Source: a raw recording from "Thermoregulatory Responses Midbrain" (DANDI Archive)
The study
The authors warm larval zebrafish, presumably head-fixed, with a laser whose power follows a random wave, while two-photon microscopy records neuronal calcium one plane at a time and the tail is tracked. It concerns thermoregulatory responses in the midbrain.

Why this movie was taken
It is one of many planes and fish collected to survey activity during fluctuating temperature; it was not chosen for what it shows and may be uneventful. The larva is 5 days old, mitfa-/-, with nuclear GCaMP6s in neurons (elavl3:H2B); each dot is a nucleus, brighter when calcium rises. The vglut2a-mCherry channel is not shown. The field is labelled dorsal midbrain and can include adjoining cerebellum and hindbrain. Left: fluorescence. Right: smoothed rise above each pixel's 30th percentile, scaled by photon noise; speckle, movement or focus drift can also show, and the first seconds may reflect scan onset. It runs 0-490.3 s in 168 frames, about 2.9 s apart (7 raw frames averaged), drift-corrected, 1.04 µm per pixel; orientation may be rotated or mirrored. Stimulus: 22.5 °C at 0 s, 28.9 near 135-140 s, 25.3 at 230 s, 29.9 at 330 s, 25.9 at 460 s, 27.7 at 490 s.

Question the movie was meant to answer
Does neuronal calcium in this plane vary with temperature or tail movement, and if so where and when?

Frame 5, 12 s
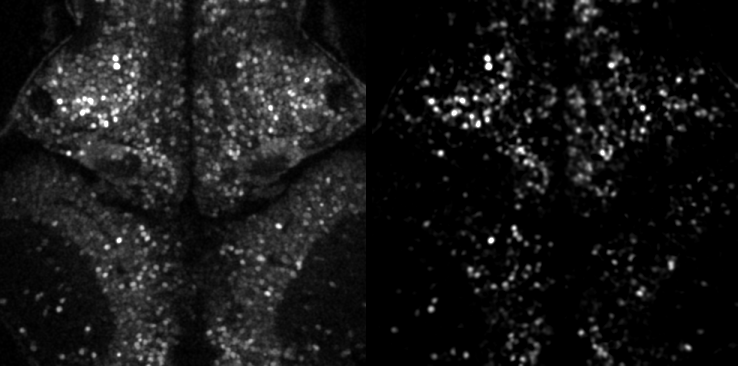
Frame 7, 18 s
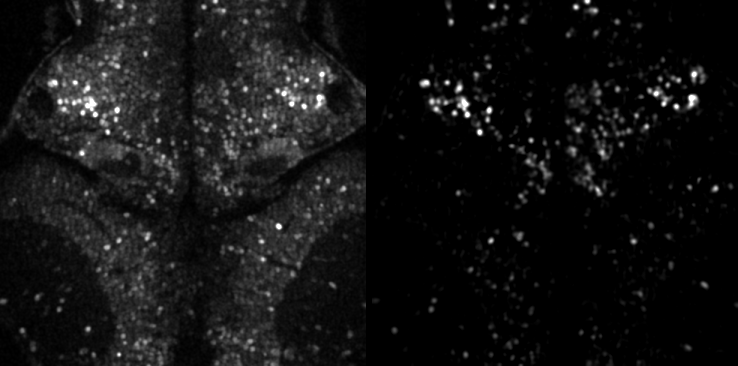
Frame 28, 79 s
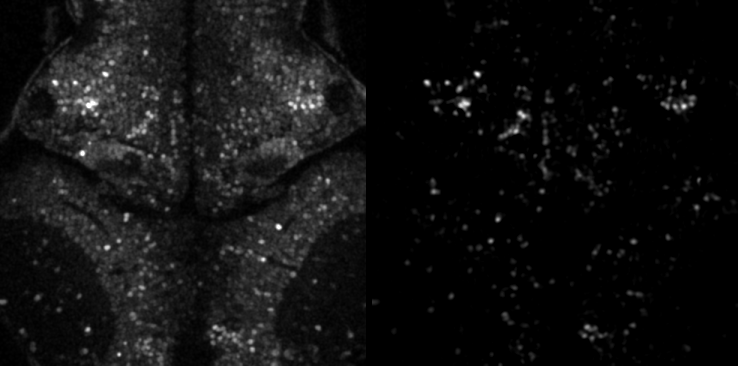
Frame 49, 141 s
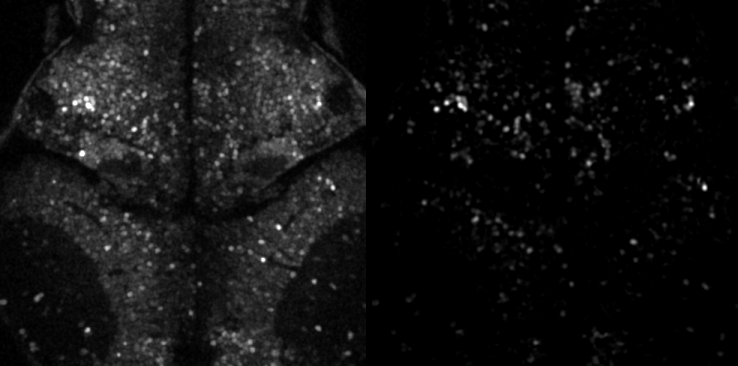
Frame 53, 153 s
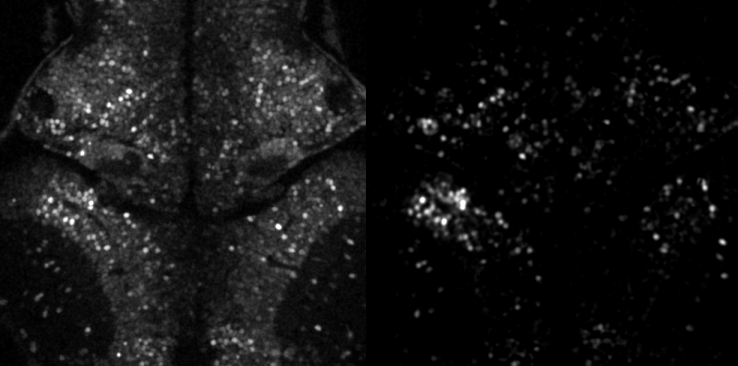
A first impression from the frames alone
A fixed ring-shaped assembly repeatedly bursts as a unit, with additional faint episodes. Seen: the same paramedian ring with a dim core brightens at about 56, 141, 164-167, 238 and 476 s, among others listed in the notes. The close-ups also suggest weak, unlisted episodes at 294 s and possibly 490 s. The outline stays in the same place, and the notes report independence from measured depth change. Inference: densely packed cells around a small neuropil core may share input or excite each other. Firing across warm and cool phases suggests a brief motor or arousal event instead of temperature.

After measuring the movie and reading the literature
The "ring" is half of a left-right pair
A small ring-shaped patch of nerve cells that flashes on one side of a larval zebrafish's hindbrain takes turns with its mirror patch, in a layout that closely matches an already known circuit biasing left and right turns and gaze.

The tests that would settle identity could not be run: there is no atlas registration, turn direction, eye position or mCherry channel here. What follows is a match by layout and dynamics.

The ring is real. A fixed patch beside the hindbrain midline brightens in 10 episodes over 490 s, by 65-170%; the 490 s episode is not supported. Sampled on a dense grid, it is more coherent than all 2156 other patches, although the mask was drawn on its own events. It is not a strict unit: of 8 detected nuclei about three follow other courses, and by that measure it is unexceptional. The dark core dimly follows the rim (r 0.64), and irregular clusters elsewhere suggest the outline is incidental.

What the first reader missed is its partner. The mirror patch is anticorrelated with it (r -0.37 raw, -0.50 after removing the global signal, negative in both halves). Both sides are more than 50% up in 0 of 160 frames where 6.0 are expected (p 0.007). The deficit weakens at low thresholds (16 against 24.0 at 20%) and is untestable at high ones. Lateral stripes share the sign of their own side (r 0.77 and -0.75), and same-side columns run caudally.

Of 5 other movies, 1 repeats this clearly: fish 8, at a position predicted from a landmark (r -0.35 raw, -0.69 regressed). One, fish 36, does so weakly (r -0.26, p 0.014 uncorrected), with lateral stripes that do not alternate. Three do not, two of them too ventral to test it.

Could processing have made this? Regressing out the global signal can create negative correlation, but raw values are negative too. Seven-frame averaging and 1 px smoothing blur neighbours, inflating coherence within the patch and between adjacent stripes, but do not create alternation. Drift is at most 0.1 px and focus proxies are uncorrelated. Some strongly negative mirror pair exists in all 6 movies, so the layout carries the identification.

That layout is published. Wolf et al. 2017 describe four rhombomere 2-3 stripes, crossed rostral clusters and left-right r -0.43; Dunn et al. 2016 report the antiphase two-photon map in 69 fish. Against the match, bursts here are about 50 s apart rather than a 20 s period, the crossed patches are weak, and the caudal columns are slightly more anticorrelated than the ring. I put it at 0.85.

No locking to temperature was found (r -0.02) and none to coarse tail activity, so the reader's motor idea is untested and general arousal does not fit alternation. The source paper mentions turn-encoding hindbrain cells but, in passages found, not this circuit. Cause is untested. Little is new.

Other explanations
R1, focus, roll or motion artefact: 0.03. For: one plane only. Against: drift <=0.1 px, focus proxies uncorrelated, lateral pairs not negative, map repeats in fish 8.
R2, another left-right tuned hindbrain group (rhombomere 4-6 saccade or integrator cells, inferior olive): 0.07. For: no atlas; caudal columns share the signal. Against: four-stripe layout just behind the cerebellum.
R3, a discrete ring-shaped assembly distinct from the oscillator: 0.03. For: highest grid coherence, 0 of 2156 patches higher. Against: same signal in lateral stripe and caudal column; irregular clusters on the mirror side and in fish 8.
R4, r1 head-direction network (PMC10166860): 0.02. For: anticorrelated partners. Against: two components explain 22% + 17% of 84 selected cells, published >80%; a weak test on noisy data.
R5, temperature-driven or global arousal burst: <0.02. Temperature r -0.02, mirror not active with it. One nominal hit, |R-L| with temperature r 0.19 (p 0.00, one of 16 tests), is reported but not relied on.

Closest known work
Nearest: PMC5608914 (Wolf et al. 2017), opened by passages: four stripes in rh 2-3 tuned to ipsiversive gaze, two rostral rh 1 clusters tuned to contraversive gaze, antiphase with eyes fixed (r -0.43). Same: stripe layout, sign pattern, r -0.37 to -0.44 here. Differs: ~20 s period, light-sheet, no heat.
PMC4841782 (Dunn et al. 2016), opened by passages: ARTR, antiphase two-photon seed map in all fish (N = 69), medial glutamatergic and lateral GABAergic clusters; turns were recorded there.
PMC10171858 (Wolf et al. 2023), opened by passages: ARTR at 18-33 °C; alternation speeds up with temperature. Here temperature fluctuates and switches are too few to test this.
PMC10166860, opened by passages: r1 head-direction ring; different dynamics.
PMC12803470: search hit only, not opened.
Left as new: only that the alternation is seen during fluctuating laser heat, without detected temperature locking.

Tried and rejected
- Surround-subtracted trace found only 8 frames above z 3, because the caudal column shares the signal.
- Nucleus detection found only 8 ring nuclei, with pair r 0.39, not exceptional; the dense grid did stand out. Both are reported.
- Rotating head-direction structure: not found, weak test.
- Temperature, tail, focus: no reliable correlation.
- The scan-minimum test is not specific: the most negative mirror pair passes it (p 0.0) in all 6 movies, often edges or unmatched patches, so negative correlation alone does not identify the circuit; layout and a predicted position are needed.
- My first draft said 4 of 5 other movies lacked the pattern; fish 36 turned out weakly positive.

